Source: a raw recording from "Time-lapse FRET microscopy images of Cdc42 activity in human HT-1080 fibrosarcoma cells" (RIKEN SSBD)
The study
Human HT-1080 fibrosarcoma cells expressing a FRET biosensor, Raichu-Cdc42 (11 recordings) or Raichu-Rac1 (8 recordings), were replated on collagen-coated glass for about 1 hour and filmed during spontaneous random migration, to relate local GTPase activity to edge movement.

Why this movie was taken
It is one of the Cdc42 recordings, not chosen for any event. The cell carries membrane-targeted Raichu-Cdc42, in 10% serum, with no recorded stimulus or drug. Widefield, 60x oil. Both panels show the same field at the same time, each 123 µm wide (0.329 µm per pixel). Left, grey: CFP + FRET emission, the amount of sensor, not activity. Right: FRET/CFP ratio, from blue (low, 1.70) to red (high, 2.04), with brightness following sensor intensity and very dim areas black. There are 121 frames; the interval is uncertain (10 min listed, about 1 min more likely), so use frame numbers. Background was subtracted and channels smoothed, but bleaching was not corrected: slow whole-cell colour drift may be technical. Fine speckle is noise; ratios at dim edges or debris are unreliable.

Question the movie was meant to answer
How, if at all, does local Cdc42 activity relate to protrusion and retraction of the cell edge?

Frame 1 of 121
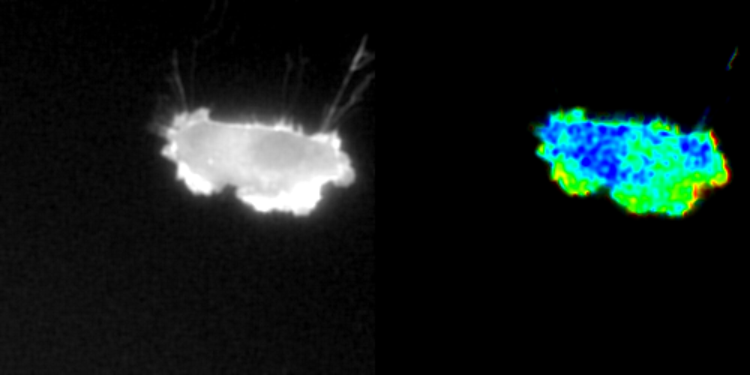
This is a single HT-1080 fibrosarcoma cell crawling on collagen. Such a cell moves by pushing its membrane out with polymerising actin at the front, gripping the collagen through integrins, and pulling in its rear with myosin. Cdc42 is one of the switches thought to steer this: GEFs load it with GTP, GAPs turn it off, and active Cdc42 can drive actin assembly through N-WASP and Arp2/3, formins and PAK. In Raichu-Cdc42, GTP loading folds the probe and raises FRET, so the ratio reports the local GEF/GAP balance. The recording asks whether that balance tracks where the edge advances or withdraws.

The cell already looks polarised. One long side carries broad, sensor-rich lobes, probably ruffling lamellipodia where membrane is folded or thick. The opposite side is smooth and trails thin, branched strands, most likely retraction fibres left as that edge withdrew, so the cell has probably been moving toward its lobes. Cdc42 activity is higher in the lobes and at one end of the cell, and lower across much of the body, especially its other half. The very highest values hug the rim, where ratios are least reliable. One frame cannot show whether these active lobes are extending, stalled or folding back.

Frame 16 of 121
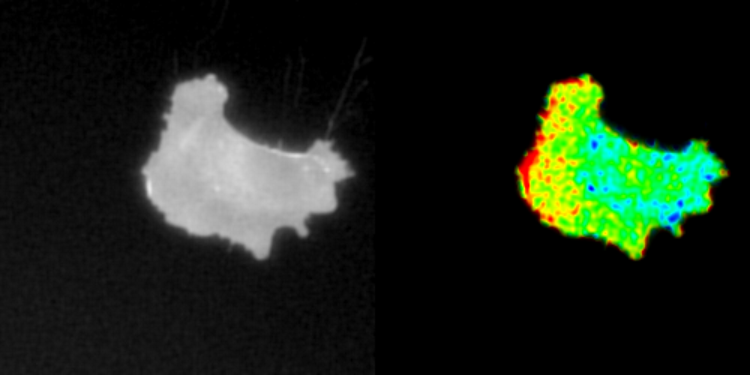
The cell has reoriented, building a new front at the end whose interior had the lowest Cdc42 activity in frame 1. The lobed side spread first, losing its sensor-bright patches as folded, ruffling membrane probably flattened onto the collagen. From about frame 6 a bud with a high ratio grew out at the corner beside the old smooth edge and became a broad arm. A second active lobe pushed out below it, and by frame 16 the cleft between them had filled, giving one continuous front.

Cdc42 activity went from scattered patches along the rim to a gradient across the cell, high well behind the new front and low at the opposite end, where the lower margin has drawn in and become ragged. The smooth edge between has bowed inward, probably under actomyosin tension. The overall ratio rise may be technical, but the gradient is not easily explained that way. Activity here accompanies protrusion; whether it leads is unresolved. The direction I inferred earlier held only briefly.

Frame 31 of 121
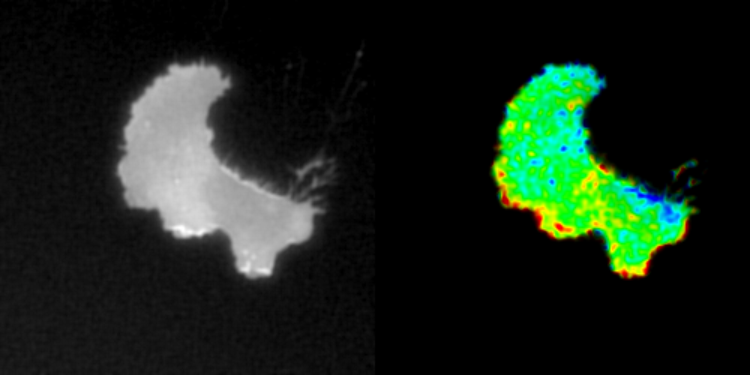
The cell is now spreading its front into a crescent while Cdc42 activity behind that front falls. The arm's tip stopped extending at about frames 21-22, just before activity there dropped to the cell average by frame 24. The arm's upper outer edge kept advancing with raised activity until about frame 26; activity there faded over frames 25-29 as the advance slowed and stopped, and the tip then turned spiky and drew back slightly. Loss of activity thus goes with the end of protrusion but, at the tip, does not precede it, so one sequence cannot show cause.

The opposite end, still low in activity, drew in throughout, most visibly from frame 26, leaving branched retraction fibres, probably as myosin pulled against lingering integrin adhesions. After frame 23 the lower lobe lengthened, and its tip became active and sensor-rich; a neighbouring lobe followed by frame 31. These are probably ruffles, whose movement between exposures could distort the ratio at the rim. The active zone moved from arm to lower margin mostly between frames 28 and 31, a relocation that uniform bleaching cannot explain.

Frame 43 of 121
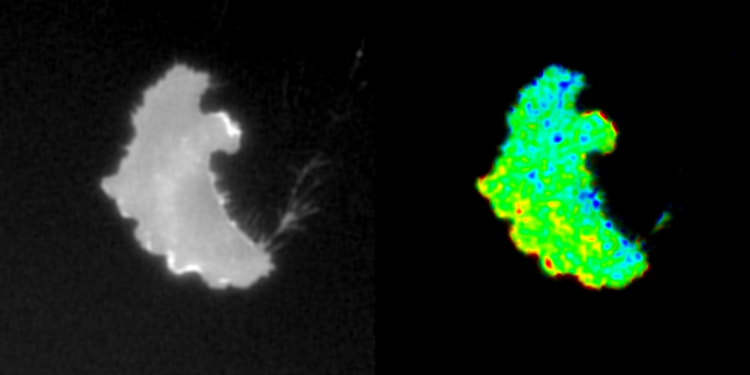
The cell is turning its lower side into the main front, while a second, smaller front opens on its formerly quiet concave edge. The lower lobes merged as the cleft between them filled by about frame 39, and this margin advanced roughly 10 µm at a fairly steady pace. Raised Cdc42 activity spread well inside it from about frame 31 and persisted to frame 43, so here a lasting active zone accompanies a lasting advance.

The opposing low-activity end withdrew, leaving retraction fibres. The old upper arm still crept outward slightly until about frame 40 with activity at or below the cell average, then narrowed as its activity fell further, probably through weaker actin assembly and continued myosin pulling.

The concave-edge bud is the informative exception: it began as a small bump in a low-ratio region by frames 33-35, and its tip showed clearly high activity from frame 36, as its main outgrowth began. Cdc42 may therefore reinforce a protrusion already begun, perhaps by Rac1. However, by frame 39 the high ratio lay mainly in its sensor-rich, probably ruffling rim, so that signal is uncertain, and a brief early Cdc42 pulse could have been missed.

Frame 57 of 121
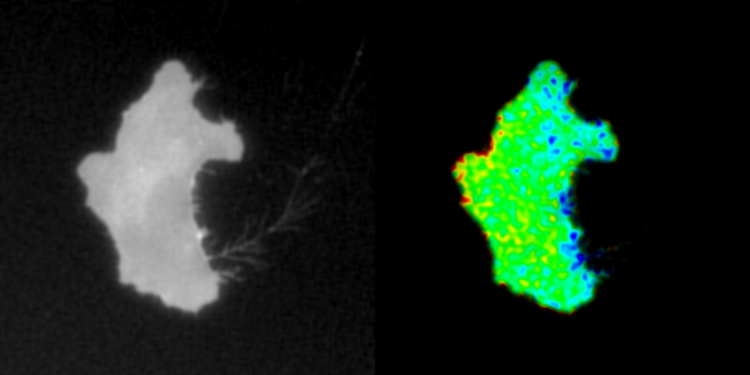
The cell is turning its long outer side into the front and the concave side into the rear. Cdc42 activity now grades across the cell, with its lowest values along the concave edge. The lower tip there was ragged by frame 46, then pulled in behind its low-activity base, stretching a branched trail of retraction fibres, probably as myosin peeled lingering adhesions.

The lower margin and its outer corner advanced first. The corner pushed out about 4 µm between frames 43 and 46, where activity was strongly raised. The lower margin gained about 8 µm overall with activity above average until frame 52, then nearly stopped as activity faded by frames 53-57.

The concave-edge bud stayed active at its rim and advanced slightly until frame 45. By frame 48 its ratio had dropped and its sensor-rich ruffle had gone. It then stalled, its tip receding only a few microns, so lower activity goes with the end of growth here without prompt collapse.

The outer-side bump was active throughout, while it advanced to frame 47, paused to about frame 51 and pushed fastest between frames 55 and 57. Activity therefore marks this site without timing its pulses, and raised activity alone does not ensure advance.

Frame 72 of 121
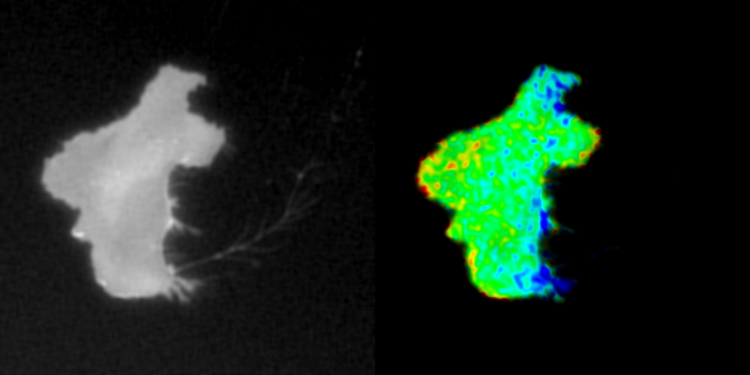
The cell is now translocating toward its outer side: that front advanced about 12 µm while the concave rear followed by roughly 9 µm, probably by myosin contraction that drew the low-activity lower tip into retraction fibres. The outer front crept forward first, filling the cleft above it by frame 65, then pushed fastest between frames 69 and 72. Activity stayed raised well behind its rim during both the creep and the push, with no clear rise before the push. Cdc42 activity therefore marks this front, but does not by itself set its speed.

The concave-edge bud, stalled at low activity, withdrew between frames 59 and 63 as its activity fell further. It regrew broadly between frames 69 and 72, its interior ratio now higher, perhaps guided by the adhesive fibres left there. Whether activity or membrane moved first is unresolved.

The upper arm widened by about 3 µm through frames 62-65 despite low activity, so high Cdc42 activity is not required for every protrusion; Rac1 could drive this one. The gain was brief: the arm narrowed again by frame 72 as its activity dropped further.

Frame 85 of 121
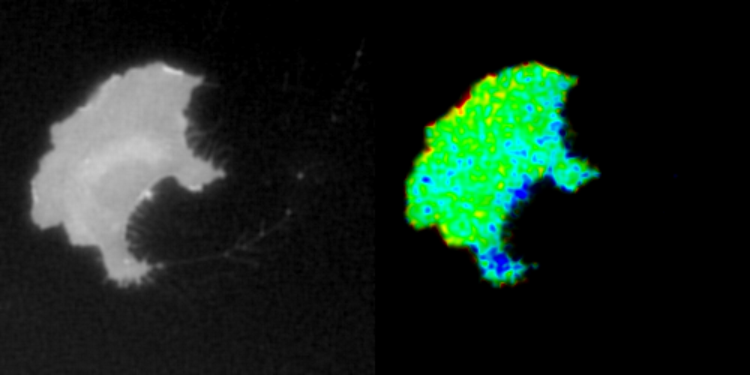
The cell is joining its separate protrusions into one broad arc, turning toward a fan shape with a concave rear. The notch between the outer lobe and upper arm began to fill by about frame 73 and had advanced about 10 µm by frame 85. Activity behind it was near the cell average at first, strengthened over frames 75-78, and stayed raised through the fastest filling at frames 80-85. Cdc42 thus rose after this advance began, but before it sped up. The outer lobe gained about 4 µm, mostly by frame 80, then all but stopped as its activity fell to the cell average.

The concave-edge bud fused with the arm by frames 74-76, then the membrane between them withdrew, leaving comb-like retraction fibres and a narrowing spike. The low-activity rear drew in around the nucleus, probably pulled by myosin, while its lower end thinned into a tail.

That tail's outer margin held until frame 74 while its rim ratio was high. It retracted between frames 74 and 77 as the ratio fell at the rim and inside, so this edge too lost activity as it withdrew.

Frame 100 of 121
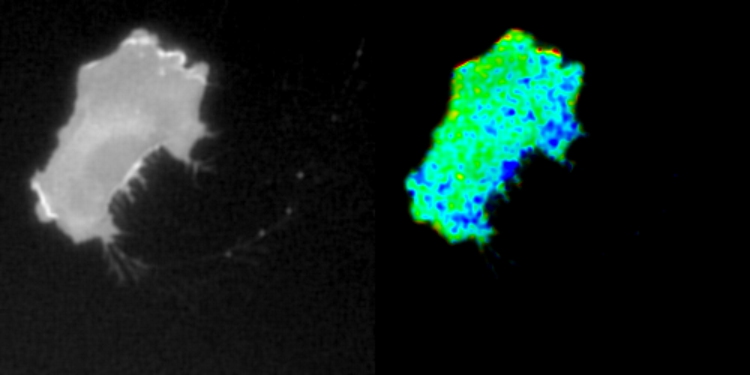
The cell is redirecting its crawl toward the upper arm, so the fan shape I expected last time has not developed. The arm's leading edge advanced about 10 µm, mostly between frames 87 and 97, then slowed. Raised Cdc42 activity already lay behind its outer shoulder before that push and lasted through frame 97; at frame 98 it weakened as the shoulder stopped advancing. This fits support of protrusion, although the slower whole-cell decline may be partly technical.

At the opposite end, the low-activity tail thinned, then withdrew roughly 10 µm between frames 90 and 95, about 2 µm per frame, leaving branched retraction fibres. The run of steady steps suggests that adhesions peeled progressively under myosin tension rather than all giving way at once.

On the arm's concave side, membrane refilled the comb of retraction fibres by frame 90 and crept forward to about frame 95. Interior activity then fell and the edge became spiky and drew back, with little net advance; the very low patches there at frames 93-94 coincide with bright, out-of-focus spots and are unreliable. The lower outer corner, probably folded membrane, brightened without advancing, and its ratio swung from frame to frame, so its activity cannot be read.

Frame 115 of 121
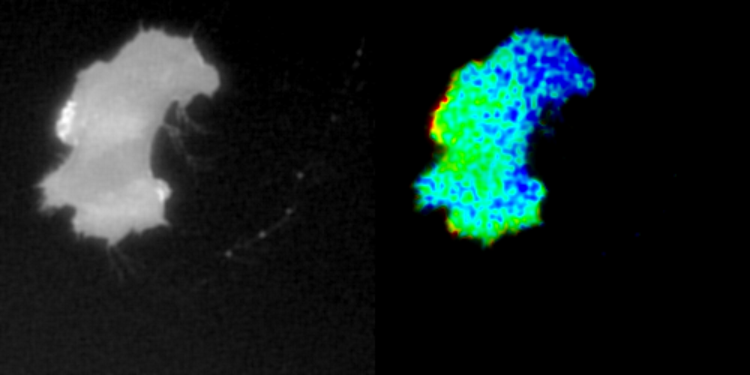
The cell has not committed to the upper-arm direction I inferred last time: new protrusions have opened near its old rear and along its outer side. A lobe started out beside the nucleus at frames 101-102, where the concave edge was low in Cdc42 activity. Its activity rose above the cell average by frames 103-104, one or two frames after the membrane moved, and stayed raised through the rest of its sideways growth to about frame 109. As at the earlier concave-edge bud, Cdc42 may reinforce a protrusion that has already started. Activity along the lobe's lower margin then strengthened at frames 111-112 as it filled downward by 4-8 µm over old retraction fibres, perhaps using their remaining adhesions.

The outer side first bowed inward to about frame 104 although activity behind it was moderately raised. It then bulged about 7 µm between frames 107 and 115, and activity climbed with it, mostly from frame 114; ruffling makes the rim ratio uncertain.

The arm's interior lost activity as its concave margin peeled back into fibres by frame 107. Its tip still crept forward about 3 µm to frame 111, then withdrew by a similar amount. Low activity again permits limited advance, but this one did not last.

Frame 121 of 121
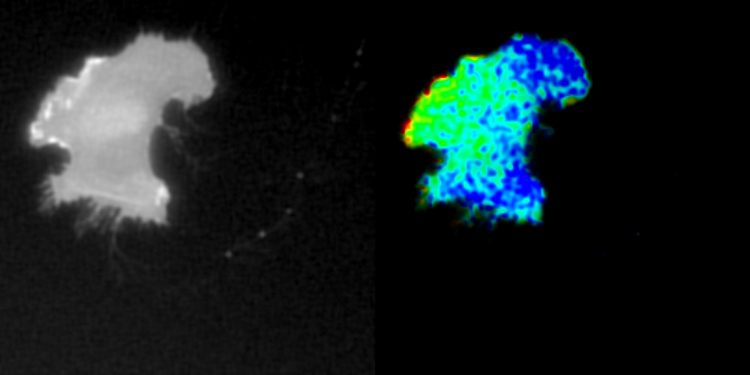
The cell is ending the recording by pushing its outer side forward while the lower protrusion I described last time collapses. The outer lobe advanced about 9 µm, including a step of up to 4 µm between frames 119 and 120. Cdc42 activity well inside it was already raised at frame 115 and climbed to a peak around frame 119 as it advanced, so the signal is not confined to the unreliable ruffling rim; this fits support or reinforcement of protrusion.

The lower margin became scalloped by frames 117-118 as its activity dropped to the cell average. Most of its withdrawal, up to about 9 µm and leaving a comb of retraction fibres, came afterward, at frames 118-121, probably under myosin pull. Activity was therefore lost as the advance ended and before the main collapse, though this does not show that its loss was the cause. The upper arm, low in activity, drew back only 1-2 µm.

Across this recording, raised Cdc42 usually accompanies protrusion and typically builds with the movement or just after it starts, while limited advance also occurs without it. That suggests Cdc42 supports edge movement alongside Rac1, adhesion and contractility; this cell alone cannot establish cause.

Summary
This HT-1080 cell crawls by pushing actin-driven membrane outward, gripping collagen and withdrawing other margins, probably with myosin. GEFs and GAPs set local Cdc42 activity, which the sensor reports. The cell shifted roughly 45 µm overall but kept changing its front.

- By frame 16 it had grown an active arm at a formerly low-activity end. That arm spread until about frame 26 and stopped as its activity faded, while the opposite end withdrew.
- The active zone jumped to the lower margin at frames 28-31, and that margin advanced to about frame 53. The outer side pushed at frames 55-57 and 69-72 as the concave rear followed.
- A concave-edge bud grew from about frame 33, collapsed at frames 59-63 and regrew by frame 72.
- The upper arm led at frames 87-97, and the low-activity tail withdrew at frames 90-95.
- A lobe near the old rear opened by frame 103, then withdrew after frames 117-118 as the outer lobe advanced to frame 121.

The early rise (to about frame 6) and later fall in whole-cell ratio may be partly technical.

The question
The movie answers this partly. Cdc42 activity is closely tied to protrusion in place. Where the edge advanced faster than 0.5 µm per frame, activity 2-8 µm behind it was above the cell median at about 85% of sites, against 28% where the edge withdrew that fast. It does not generally lead. At fixed sites 3-5 µm inside the edge, activity matched edge speed best in the same frame or one frame later, and three other Cdc42 cells in the dataset gave the same result.

- Activity strengthened after outgrowth began at the concave-edge bud (33-36), the notch (73-78) and the late lobe (101-104).
- At the outer side (43-72) it stayed raised through both pauses and pushes, so it marked the front without timing its pulses.
- Protrusions tended to stop as activity faded: the arm (25-29), lower margin (53-57), outer lobe (80-85) and arm shoulder (98). The lower margin's activity fell before its main collapse (116-121).
- The upper arm widened at low activity (62-65), and its tip crept forward at low activity (104-111), but both gains were soon reversed.

Cdc42 probably supports or reinforces protrusion; high activity is neither strictly required nor sufficient. In PDGF-stimulated fibroblasts, Cdc42 instead stays active through stalling and retraction [PMC4766498]. Unperturbed cells cannot establish cause, the uncertain interval prevents measuring delays in minutes, and movement between exposures could distort the ratio near a moving edge.

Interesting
1. Membrane regrew over earlier retraction fibres (frames 69-72, about 90, 112-115). Remaining adhesions might guide re-extension, a form of spatial memory. The overlap is clear but guidance is uncertain, since chance could explain it. Test: label paxillin, cut fibres with a laser and compare regrowth with fibre-free edges.

2. A branched trail at frame 72 thinned by frame 100 to a row of four sensor-bearing beads, some still joined by faint fibres, and these stayed in place to frame 121. They could be migrasomes, which form at tips and branch points of retraction fibres [PMC9786993], or simply fragmenting fibres. I am confident that beads remained, not of their identity. Test: image tetraspanin-4 and use electron microscopy.

3. The strongest Cdc42 zone moved between protrusions: arm to lower margin (frames 28-31), outer lobe to notch (72-79), then lower to outer lobe (113-121). Fronts may compete for GEFs or through membrane tension. Confidence is moderate to low, because several active zones sometimes coexisted. Test: activate Cdc42 optogenetically at one front and measure activity at the others, with and without altered tension.

